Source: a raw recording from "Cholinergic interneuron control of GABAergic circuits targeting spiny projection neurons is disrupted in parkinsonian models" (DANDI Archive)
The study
The authors compare control mice with Parkinson's disease model mice to ask whether and how striatal cholinergic interneurons' influence on GABAergic circuits targeting spiny projection neurons differs. As part of this, electrically evoked acetylcholine release was imaged in 280 µm sagittal brain slices, with repeated trials per field.

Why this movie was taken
It is one of many trials in that collection, not chosen for what it shows. Model mouse 1, slice 1, field 2, trial 1; male C57BL/6, keyword dopamine depletion (exact model not stated). Two-photon imaging (920 nm) of striatum with GRAB-ACh3.0, a membrane sensor that brightens on binding extracellular acetylcholine. Left: fluorescence, fixed contrast. Right: dF/F against the 3 s before the pulse, black -20%, white +150%. The disc is 50 µm across (0.13 µm per pixel); black corners and central dot are unscanned. 229 frames, about 51 ms apart, 0 to 11.71 s. One electrical pulse is logged at 4.95 s, from a bipolar electrode outside the field. Smoothing over 3 frames and in space blurs brief or small changes; flicker is photon noise; motion and bleaching are uncorrected. Orientation may be rotated or mirrored. No structures are labelled.

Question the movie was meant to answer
Does the acetylcholine signal change around the single pulse and, if so, when, where, how strongly and for how long?

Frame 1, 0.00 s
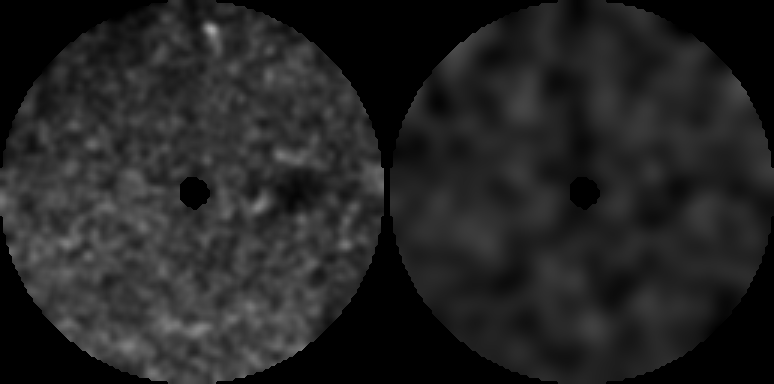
The striatal neuropil here is at rest, about 5 s before the pulse, and its extracellular acetylcholine shows no organised release event: dF/F lies near zero, with only low, patchy mottling that photon noise can explain. Resting acetylcholine need not be absent, because dF/F reports only departures from baseline.

In striatum generally, acetylcholine comes mainly from sparse, spontaneously active cholinergic interneurons, whose dense, branching axons reach spiny projection neurons, GABAergic interneurons and dopamine terminals. Acetylcholinesterase hydrolyses it rapidly, so the signal reflects release balanced against breakdown and diffusion, filtered by the sensor's own kinetics. M2/M4 autoreceptors restrain further release, and dopamine restrains the interneurons through D2 receptors, a brake that dopamine loss would be expected to weaken.

GRAB-ACh3.0 sits in membranes, so the fine, nearly continuous grain of the fluorescence fits tightly packed dendrites, axons and other processes. A dark patch several micrometres wide beside the centre, with brighter spots at its edge, is probably a cell body or small vessel lacking surface sensor. No cholinergic cell can be identified.

The electrical pulse should depolarise local axons, including cholinergic ones, testing how much acetylcholine they release and how quickly it clears.

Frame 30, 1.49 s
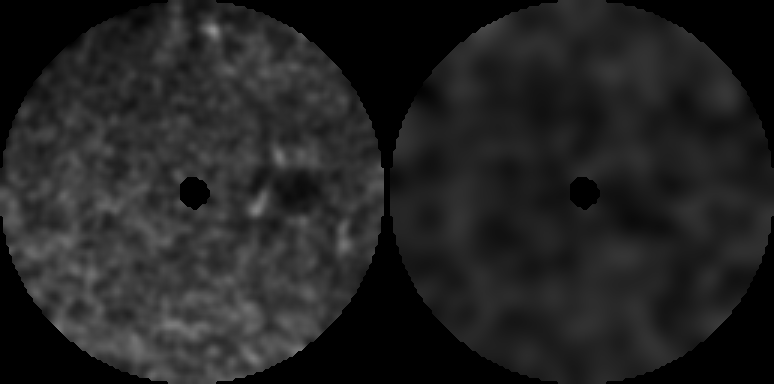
The striatal neuropil stays at rest, with acetylcholine release and clearance apparently in balance across the field. Patches of dF/F come and go without growing, spreading or recurring in one place, and a faint spot near 0.5 s is gone by the next sampled moment, so none counts as a release event. The field mean does slide slowly, from about +4% to +2% over this interval. A fall of similar size opens other recordings from this set, control mice included, so early sensor bleaching is a likelier cause than a real fall in resting acetylcholine, though the signal alone cannot separate them.

Interneurons often keep firing spontaneously in slices, so this quiet does not show they are silent. Asynchronous release from many axons, hydrolysed quickly by acetylcholinesterase, would probably give a steady tone or transients too small or brief to survive the noise and smoothing.

The sensor-poor patch and the bright, short process beside it persist, supporting real anatomy, probably a cell body or small vessel bordered by labelled membrane.

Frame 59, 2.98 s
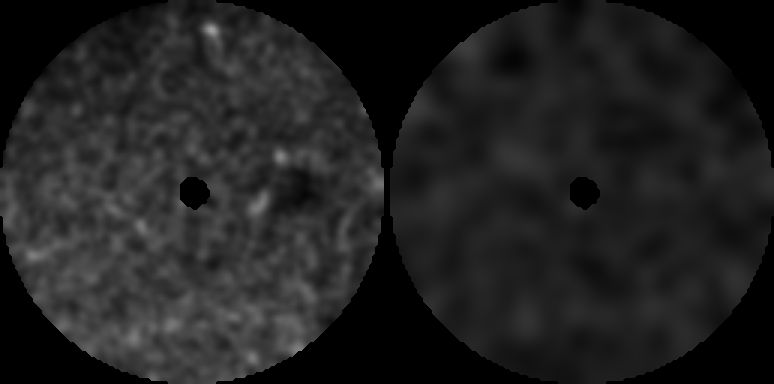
The striatal neuropil remains at rest, with no burst of acetylcholine release in the sampled moments. Weak patches of dF/F, brighter or darker, change place every quarter second without growing or spreading, as photon noise would. From about 1.95 s the tissue is inside its own baseline window, so its mean dF/F is pinned near zero. Only departures within the window are informative now, and none stands out.

A coordinated discharge of cholinergic axons, whose arbors overlap densely in striatum, would probably raise the sensor signal across much of this 50 µm field, so its absence argues against a large synchronous event here. It leaves open sparse, unsynchronised firing, and it cannot show whether dopamine depletion has altered resting tone.

The sensor-poor patch, its bright borders and a thin process farther out hold their places, so the tissue is steady enough for comparison with the response to the pulse, still about 2 s away.

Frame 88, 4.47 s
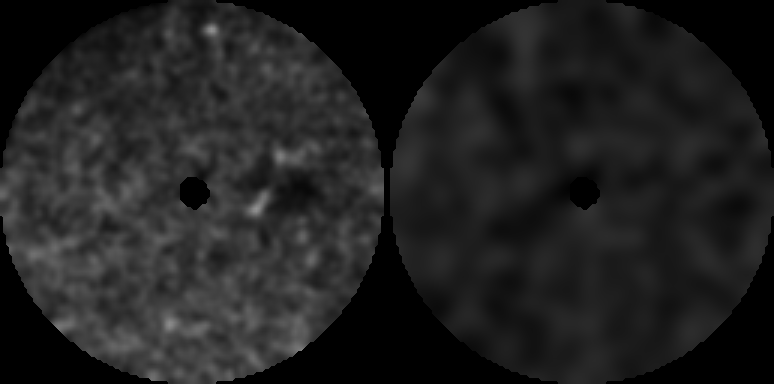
The striatal neuropil has not visibly changed: about half a second before the pulse, it shows no sign of a coordinated acetylcholine release event. Faint patches of dF/F, including weak streaks near the centre at 4.47 s, differ from one sampled moment to the next and stay within the earlier flicker. The sensor-poor patch and its bright borders keep their places, so focus and position are holding.

With no large synchronous discharge in the sampled moments, the cholinergic terminals here probably meet the pulse without strong recent depletion of releasable vesicles or a fresh surge of M2/M4 autoinhibition. In other striatal slice work, a preceding release event depresses the next one, so this quiet matters for reading the response. Ongoing asynchronous firing could still set a background level of both, which dF/F cannot reveal. A rise that begins at 4.95 s and covers much of the field would therefore stand out clearly from this baseline.

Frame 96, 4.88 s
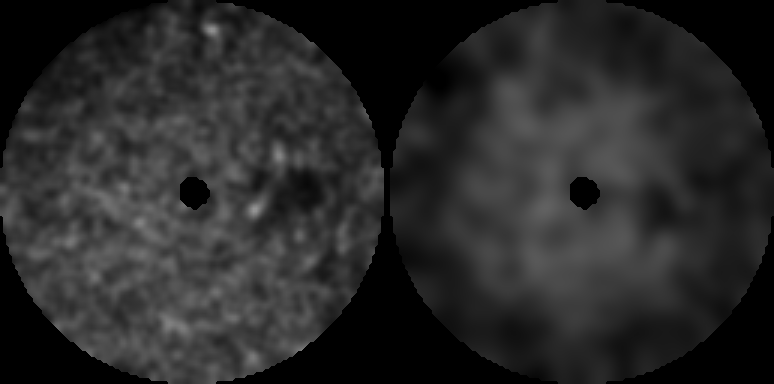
The striatal neuropil goes from rest to what is probably the onset of the evoked acetylcholine response. Through 4.83 s dF/F only flickers near zero, then at 4.88 s GRAB-ACh3.0 brightens across a broad central zone, to roughly +20 to +30%, while the periphery stays near baseline. One spot stays near zero: the edge of the sensor-poor patch, at its short bright process. That process is brightly fluorescent, so its silence cannot be put down to missing sensor signal alone.

The rise appears just before the logged pulse, but three-frame smoothing mixes in the next frame, which spans 4.95 s, so this need not be anticipatory release. The same averaging would dilute its true size. The round shape, centred on the unscanned dot, is probably also a timing effect: in a spiral scan, only the part read after the pulse would brighten. Other recordings from this set, control mice included, begin with the same centre-first frame, which makes a local central source or a spontaneous discharge unlikely.

Underneath, the pulse probably fires cholinergic axons directly, and calcium entry triggers vesicle release within milliseconds.

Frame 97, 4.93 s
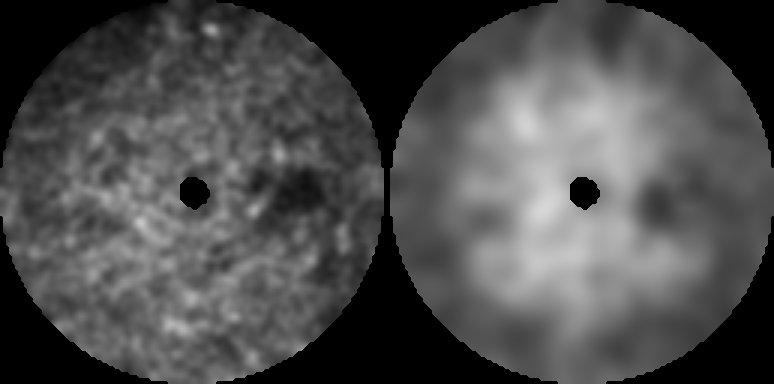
The cholinergic axons have now clearly released acetylcholine, and the sensor signal is rising steeply across the neuropil. In one frame GRAB-ACh3.0 climbs from about +30% to roughly +80 to +110% over the central zone, with small patches higher, and the periphery, near baseline before, now reaches about +25 to +40%. A change this large and widespread is far beyond the earlier flicker. It also shows in the fluorescence itself, and supports reading 4.88 s as the averaged front of the evoked response.

Many terminals firing together probably outpace acetylcholinesterase briefly, while sensor binding adds its own delay. The weaker rim still fits scan timing; if so, it should catch up next frame, whereas a lasting gradient would favour uneven release or sensor expression. The brighter patches may mark denser release sites, but noise cannot be excluded. The weakest place, at about +20%, is the bright process bordering the sensor-poor patch. Its fluorescence was already high at rest, so it probably carries signal that acetylcholine cannot change, such as internal sensor or autofluorescence.

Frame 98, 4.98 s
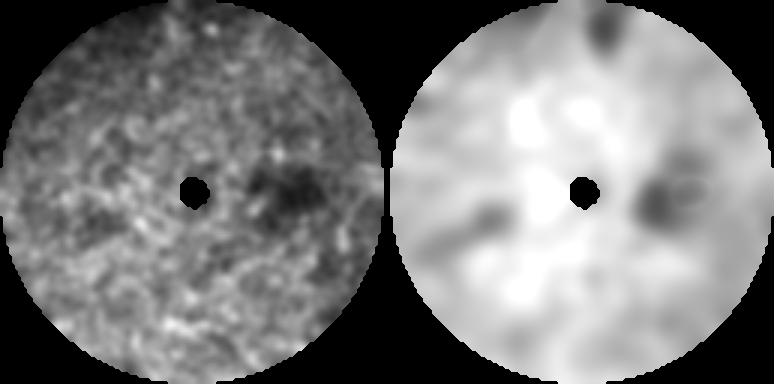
Acetylcholine release has now spread its effect across the whole field, and the sensor signal is still rising. GRAB-ACh3.0 averages about +140% near the centre, with a few patches beyond the +150% display limit, while the outer neuropil jumps from about +25 to +40% to roughly +90 to +120%. This catch-up supports scan timing: the outer region is following about one frame behind, as expected if the three-frame average still includes its pre-pulse reading. Diffusion from a central source is therefore less likely, and any remaining gradient should shrink next frame.

Within this shared rise, some places respond less: the bright process bordering the sensor-poor patch, at about +30 to +45%, an elongated strip on the opposite side of the centre, and a small spot at the rim that lies on a bright punctum. None of these was dim at rest; the strip looks dark now only because its surroundings have brightened past it. They are probably structures with much fluorescence that does not sense acetylcholine, rather than tissue lacking acetylcholine. The broad response fits overlapping cholinergic arbors firing together, with terminals releasing faster than acetylcholinesterase clears.

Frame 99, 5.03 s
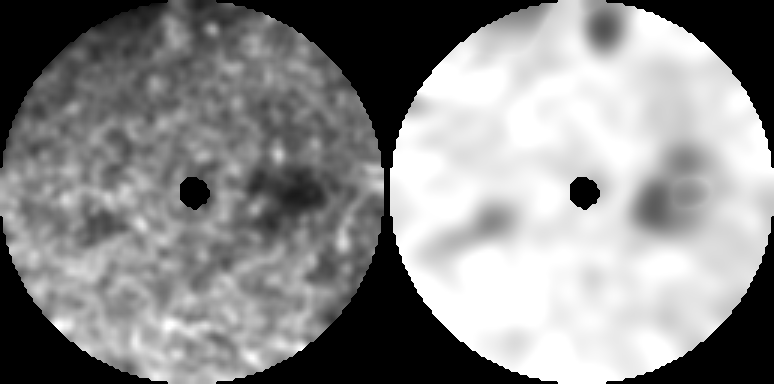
The acetylcholine response now fills the neuropil and is close to its peak, about 80 ms after the pulse. GRAB-ACh3.0 in the outer neuropil climbs to the central level, about +130% to beyond the +150% display limit, while the central zone barely gains. The fluorescence itself is not clipped and gives a field mean of about +135%, with the centre already level since 4.98 s, so no large further rise is hidden. The centre-to-edge gradient has gone, as scan timing predicted, which favours near-simultaneous release from overlapping cholinergic arbors over a wave spreading outward.

The levelling at the centre suggests that the release burst is largely over and that sensor binding is catching up, with acetylcholinesterase already opposing further accumulation.

The bright process, the strip and the rim punctum still respond weakly, now with sharp borders, so they are stable anatomy. Extra unresponsive fluorescence dilutes dF/F there. They also gain less fluorescence outright, the process about half and the rim punctum under a third as much as nearby neuropil, so they probably contain less responsive surface sensor too. The dark patch beside the process rises nearly as much in relative terms as the field, perhaps because much of its faint light is scattered from surrounding neuropil.

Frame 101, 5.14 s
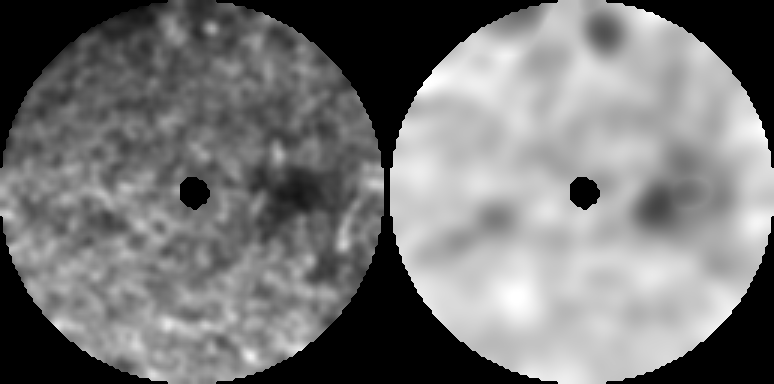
The acetylcholine response has passed its peak, and the neuropil is now losing signal about 0.1 to 0.2 s after the pulse. GRAB-ACh3.0 eases to about +124% at 5.08 s, then to a mean near +107% by 5.14 s, from about +135% in the unclipped fluorescence at 5.03 s. This places the smoothed peak at 5.03 s and shows the fall beginning at once, without a plateau.

The centre and periphery decline together, with no retreating front, so clearance is probably local throughout the tissue: acetylcholinesterase hydrolyses transmitter after a brief release burst, helped by diffusion. Acetylcholine also takes time to leave the sensor, so free transmitter has probably fallen faster than the fluorescence. Nothing suggests a second release wave.

A few patches stay near +140 to +150%, perhaps from stronger release, slower clearance or more responsive sensor. The weakly responding process, strip and rim punctum hold their places, so tissue movement does not explain the fall.

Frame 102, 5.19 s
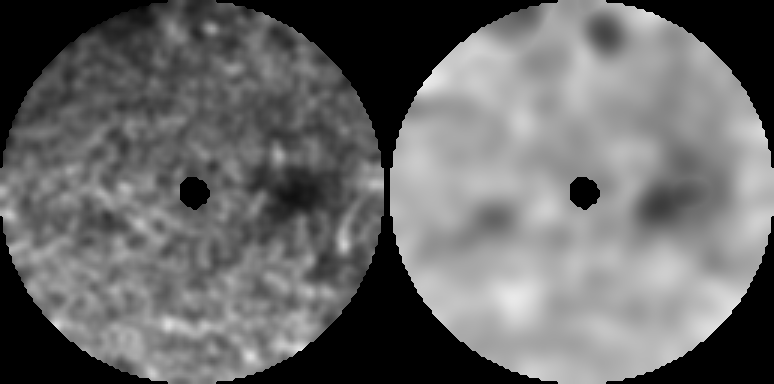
The striatal neuropil keeps clearing its evoked acetylcholine, about a quarter of a second after the pulse, with no sign of renewed release. GRAB-ACh3.0 falls from roughly +100 to +120% to about +85 to +100% across most of the field, and centre and rim dim together, again favouring local clearance everywhere over transmitter draining from one source.

Losing perhaps a seventh of the signal in one frame would, if it continued, imply a decay over a few hundred milliseconds. Acetylcholinesterase probably acts faster than that, so much of this slope may reflect acetylcholine leaving the sensor, plus any continuing low release.

A few brighter patches persist, including one beyond the weakly responding strip. They could mark stronger release or more responsive sensor, but adjacent smoothed frames share raw data, so persistence over one step is weak evidence. The strip, sensor-poor patch and rim spot stay put, which fits fixed anatomy.

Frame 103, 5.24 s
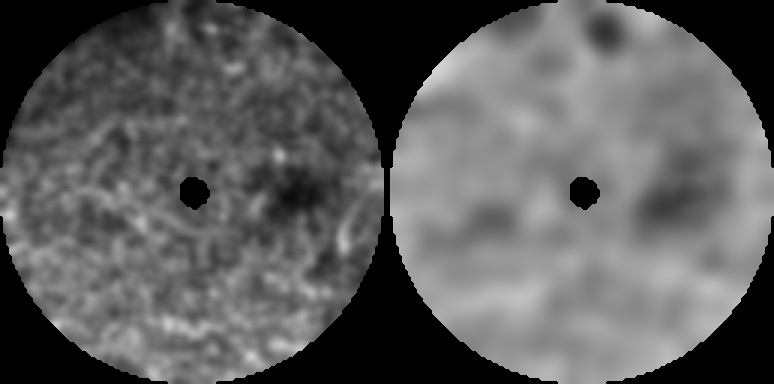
The neuropil keeps clearing its evoked acetylcholine, about 0.3 s after the pulse. GRAB-ACh3.0 eases from about +85 to +100% to roughly +70 to +85% across most of the field. The step is similar to the previous one, and centre and rim again fall together. With no rebound, nothing suggests that the pulse recruited a second volley of cholinergic firing, though low asynchronous release could hide within the decline.

The brightest patch beyond the weakly responding strip drops from about +135% to +105% and smears into a band, but it stays about 1.4 times the field mean, as it was near the peak. It is therefore decaying with its surroundings from a higher level. That favours a modest local difference in release or sensor responsiveness over noise alone.

The bright process and rim punctum change less in absolute terms while the neuropil falls toward them, as expected where the responsive signal is small. Acetylcholinesterase has probably removed much of the released transmitter, with sensor unbinding and any lingering release shaping the rest of the slope.

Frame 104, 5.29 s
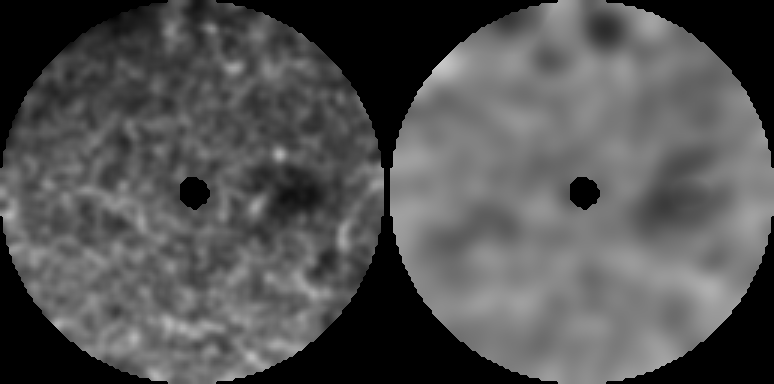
The neuropil keeps clearing its evoked acetylcholine about 0.34 s after the pulse, and the sensor signal is now roughly half its peak. GRAB-ACh3.0 slips from about +70 to +85% to roughly +55 to +75% across most of the field, with no rebound or moving front. From a smoothed peak near +135%, half-decay takes about a quarter of a second. That is probably slower than acetylcholinesterase removes free transmitter near release sites, so sensor unbinding, perhaps with some lingering release, likely shapes this tail.

The band beyond the weakly responding strip fades from near +105% to about +80% and loses its outline, yet it is still about a third above the field mean. A local excess that scales with the shared decay fits a lasting tissue difference, though this does not separate stronger release from more responsive sensor. The strip itself now looks like two joined lobes, so its exact outline is noisy, though its position still fits underlying anatomy. The bright process and rim punctum stay low and in place.

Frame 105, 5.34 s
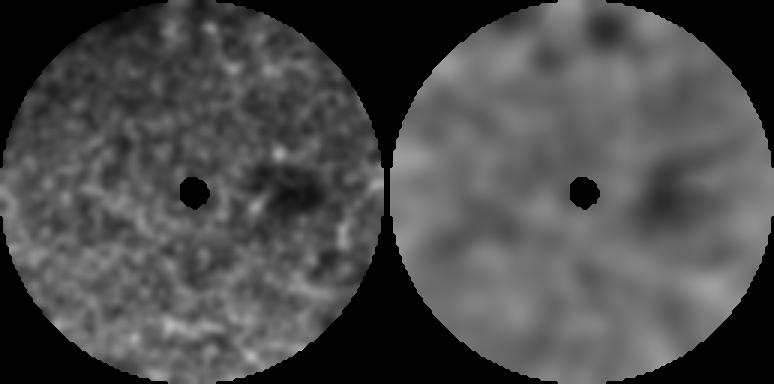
The neuropil is still clearing its evoked acetylcholine, about 0.4 s after the pulse, at a steady fractional rate. GRAB-ACh3.0 eases from about +55 to +75% to roughly +45 to +60% across most of the field, with centre and rim falling together. Since 5.14 s each frame has lost about a sixth of the remaining signal, so the absolute steps have shrunk; that resembles a single exponential with a time constant near 0.3 s.

One smooth decay across the field suggests that a common process sets it. Sensor unbinding is a candidate, but it is unlikely to act alone: the same sensor decays with time constants from about 0.22 to 0.38 s in recordings from other mice of this set, and in other striatal slices an acetylcholinesterase inhibitor prolongs single-pulse GRAB-ACh3.0 signals (PMC13449880). Hydrolysis, diffusion and slowly declining release probably contribute too, and this trace cannot apportion them.

The edge of the bright process remains the weakest place near the centre, at about +10 to +20%. The outline of the weak zone shifts between frames while the dark patch and process hold still, so that shift is probably noise. The remaining signal is well above the pre-pulse flicker, so recovery is incomplete.

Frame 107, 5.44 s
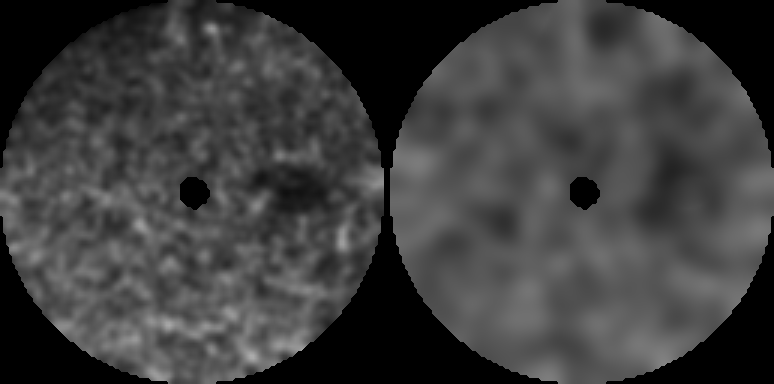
The neuropil goes on clearing its evoked acetylcholine signal about half a second after the pulse. GRAB-ACh3.0 slips from about +45 to +60% to roughly +25 to +45% across most of the field, still losing about a sixth per frame, which supports the single-exponential decay of around 0.3 s. No plateau or rebound appears, so any lingering or secondary release is too weak to slow the decline noticeably.

The sensor tail probably outlasts the free transmitter. In other striatal work, synchronous cholinergic firing acts through nicotinic receptors on GABAergic interneurons and can begin to inhibit spiny projection neurons about 11 ms later (PMC9142149), so that circuit effect may start long before the sensor peaks and may be much briefer than this fluorescence.

The neuropil has closed most of its lead over the bright process and rim punctum, which stand at about +5 to +15%. New dim patches elsewhere match no clear anatomy and are probably noise showing through as the response shrinks, rather than places of faster hydrolysis.

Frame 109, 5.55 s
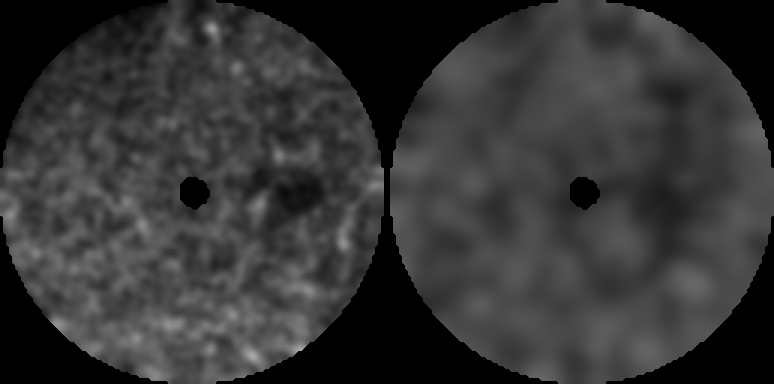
The neuropil keeps clearing its evoked acetylcholine signal about 0.6 s after the pulse, and most of the response is gone. GRAB-ACh3.0 slips from about +25 to +45% to roughly +15 to +30% across most of the field, close to what a 0.3 s decay predicts, so nothing yet suggests a slower second phase of release or clearance.

The bright process beside the dark patch is already within a few percent of baseline. The strip on the opposite side of the centre, still visible at 5.44 s, has nearly blended into its surroundings, as expected when a weakly responding structure is seen against a shrinking response. One small patch near the rim stays brighter, at about +45%, but smoothing and noise could produce that.

What follows may be informative: in other striatal slices, cholinergic interneurons pause for over half a second after synchronous thalamic excitation, and this pause is lost in parkinsonian mice made dyskinetic by L-DOPA (PMC12187130). A pause could carry the signal below baseline if resting tone is high enough. No such undershoot is visible yet.

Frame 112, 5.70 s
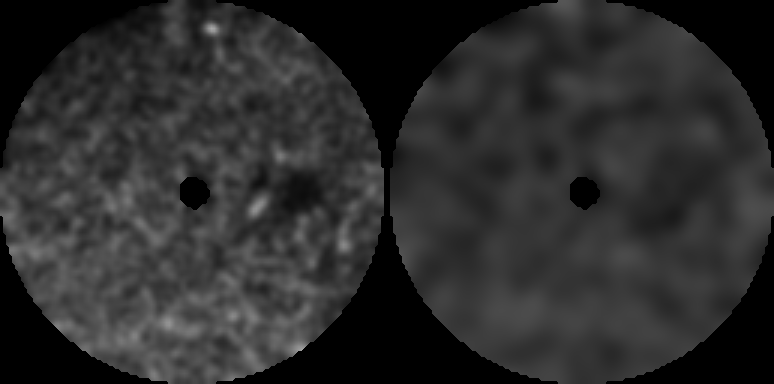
The neuropil has cleared most of the remaining evoked signal and is approaching baseline about 0.75 s after the pulse. GRAB-ACh3.0 eases from about +15 to +30% to roughly +5 to +20%, still close to the 0.3 s decay. The field mean remains slightly positive, and the dimmest patches lie near zero, so there is no undershoot that would indicate a loss of resting acetylcholine. A pause in cholinergic firing could still be masked by the sensor's slow tail, or resting tone may be too low to reveal one.

The brighter rim patch seen at 5.55 s fades into its surroundings by 5.70 s, giving no support for sustained local release. The short process beside the sensor-poor patch looks sharper in fluorescence, but without a matching dF/F rise this is not evidence of a release site. The sensor-poor patch itself is now only faintly distinguishable in dF/F, as expected once little response remains to be diluted. Acetylcholinesterase has probably kept pace with any ongoing release.

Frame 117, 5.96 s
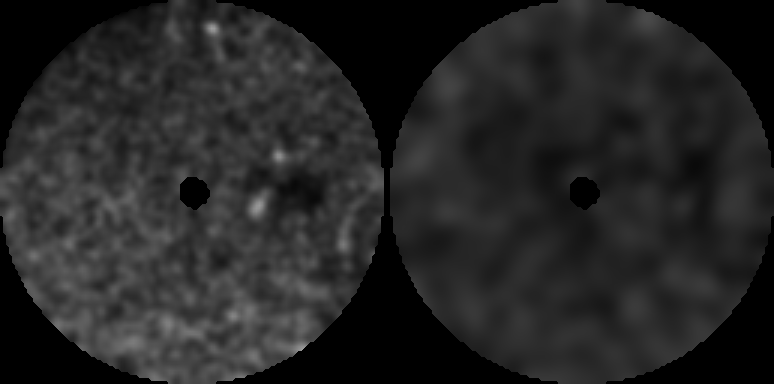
The neuropil has now cleared nearly all of the evoked acetylcholine signal, about 1 s after the pulse. GRAB-ACh3.0 slips from roughly +5 to +20% to about -5 to +10%, with the field average near +5%, as the 0.3 s decay predicts. The decline slows as it nears baseline, without a rebound, so nothing suggests renewed synchronous release.

The slightly negative patches, including one beside the centre, are small and within the pre-pulse flicker, so they are not evidence of a cholinergic pause. A pause would be expected to produce a broader, lasting undershoot, provided resting acetylcholine is high enough for the sensor to report its loss.

The weak zone around the dark patch no longer stands out in dF/F, although the patch and its bright borders remain in fluorescence, which supports a small responsive fraction there rather than distinct clearance. The short process and bright spot at its border look more conspicuous because the neuropil around them has dimmed while their own fluorescence changed little. That steady brightness again suggests fluorescence that acetylcholine scarcely affects, such as internal sensor or autofluorescence.

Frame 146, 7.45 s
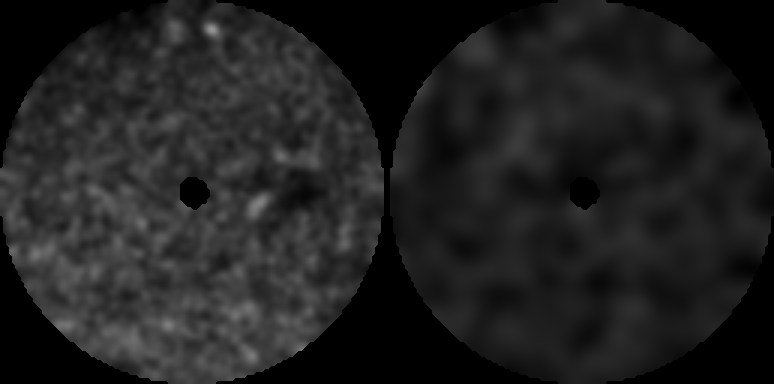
The striatal neuropil returns to its resting acetylcholine signal and stays there to about 2.5 s after the pulse. The main response is over by about 1.3 s, but GRAB-ACh3.0 keeps a slight positive offset of about 3% until roughly 6.7 s, somewhat more than the 0.3 s decay alone would leave. That could be a trace of residual release or slow clearance, although baseline drift is of similar size. The signal then only flickers within about 2% of zero, with patches that change place between sampled moments as they did before the pulse, so there is no sign of a sustained rise in tone.

No broad, lasting undershoot or rebound appears, so there is no evidence here of a cholinergic pause or of renewed synchronous firing. A dip of a few percent could hide in the noise or be confused with bleaching, and low resting acetylcholine would also conceal a pause. Terminals may still be recovering from vesicle depletion or M2/M4 autoinhibition, which only a second pulse would test.

The sensor-poor patch and its bright borders persist in place, so the tissue has not visibly shifted.

